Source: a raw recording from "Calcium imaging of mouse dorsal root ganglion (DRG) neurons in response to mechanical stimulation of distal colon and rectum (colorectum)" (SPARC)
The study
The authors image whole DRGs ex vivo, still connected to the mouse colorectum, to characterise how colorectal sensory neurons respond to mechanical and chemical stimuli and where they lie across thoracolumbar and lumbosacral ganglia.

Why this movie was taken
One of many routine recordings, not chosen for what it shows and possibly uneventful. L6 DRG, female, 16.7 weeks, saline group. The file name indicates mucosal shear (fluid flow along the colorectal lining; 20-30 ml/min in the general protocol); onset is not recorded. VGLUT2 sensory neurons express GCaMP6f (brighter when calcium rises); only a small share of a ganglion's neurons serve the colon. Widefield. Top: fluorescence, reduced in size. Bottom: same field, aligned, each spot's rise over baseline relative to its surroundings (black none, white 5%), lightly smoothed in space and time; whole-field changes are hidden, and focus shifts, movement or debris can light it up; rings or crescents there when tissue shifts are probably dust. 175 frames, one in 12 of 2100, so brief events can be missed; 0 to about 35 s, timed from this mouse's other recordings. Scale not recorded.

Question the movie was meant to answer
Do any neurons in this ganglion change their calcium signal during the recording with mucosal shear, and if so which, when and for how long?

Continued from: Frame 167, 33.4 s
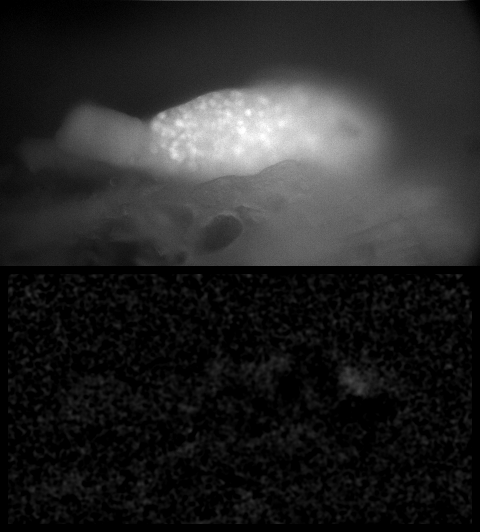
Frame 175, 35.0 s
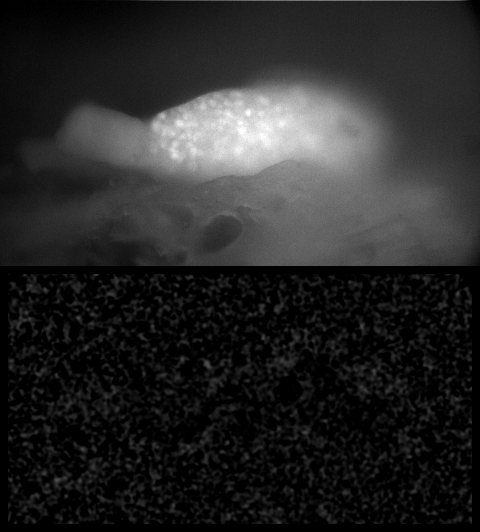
The ganglion ends the recording mostly at rest, but two neurons have not fully recovered. The larger edge soma is still about 3.6% above its starting level at 35.0 s and the dimmer inner soma about 2.6%, both hardly changing since 33.4 s. Low-rate firing or slow calcium clearance could hold them there. The larger soma's place looks dark in the map only because the map's baseline is higher than its starting level. The smaller edge soma, the brighter inner soma and the upper-edge soma are within 1% of where they began.

The patch in the blurred end weakens from 34.4 s and is nearly gone by 35.0 s without becoming rounded, which fits tissue settling rather than a neuron.

A small rounded spot near the cluster's upper margin gathers from 34.2 s and rises about 2 to 3%. It lies about two soma widths from the upper-edge responder, so it is probably a different neuron beginning to fire, although the rise is only a few times the noise and the recording stops before it can be followed.

Overall, five neurons responded convincingly from about 6 s: a touching pair at the cluster's edge, an inner pair and one near the upper edge. Only the smaller edge neuron showed clear repeated bouts. Without a recorded flow onset, shear is the likely but unproven cause.

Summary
Sensory neurons in the L6 ganglion relay signals from the periphery. When spikes reach the soma, calcium entry brightens GCaMP6f, which in this type of preparation usually recovers within 1 to 2 s (PMC6513768). Most somata showed no resolvable response. Just before 6.0 s the tissue began to shift and five somata began to brighten. Two touch at the edge of the focused cluster: a larger one rose to about 9% by 8 s, eased to 7% by 17 s, held there until 28 s and was still near 4% at 35 s; a smaller one reached 8 to 9%, fell to 1% by 18.3 s, rose again to above 8% from 20 to 24.5 s, and made a weaker third rise near 27 s. An inner pair held about 6% and 4 to 5% for most of the time. A fifth, near the upper edge, rose in flickering bursts to nearly 10% at 17.3 s. All fell together from about 28 s. A further neuron fired briefly at 30.2 to 31.8 s. The ganglion rocked about once a second from 11 to 20 s and settled near 28 s.

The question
Largely answered for which and when, not for why. Five neurons changed their calcium signal from about 6 to 28 s, four of them for most of that time and the upper-edge one in bursts. The changes of 5 to 10% are several times what the sub-pixel shifts could produce, touching somata changed independently, and the same somata respond in this mouse's distension recording, some of them before its large shift. Shear is the likely cause: in a shear recording at another depth, neurons switch on at 5 to 6 s and late activity falls at 27 to 28 s, with little tissue movement. But no flow onset or no-flow control is recorded, so nerve tugging cannot be excluded. An early patch (1 to 5 s) and a small spot at 34 to 35 s remain uncertain.

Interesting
1. Touching somata fired differently: the larger edge neuron stayed high while the smaller fell silent and restarted. Neighbouring afferents may have endings in different parts of the colorectum or adapt at different rates. Confidence is high that the time courses differ, low for the cause. Repeated timed shear, with local probing to map each receptive field, would test it.

2. The same five somata responded in the shear and distension recordings. Afferents answering both are described as muscular-mucosal (PMC6513768), so shear flow here may have recruited that class, or may also have stretched the wall. Confidence is moderate for the overlap, low for the class. Measuring luminal pressure during shear would separate the two.

3. The upper-edge neuron flickered every 1 to 2 s while the ganglion rocked about once a second, without following it closely. Pulsing flow or small contractions might drive bursts, or the firing may be intrinsically irregular. Confidence is moderate that the flicker is calcium, low for the link. A recorded pump signal, a calcium-insensitive second fluorophore and blocking muscle contraction would test it.

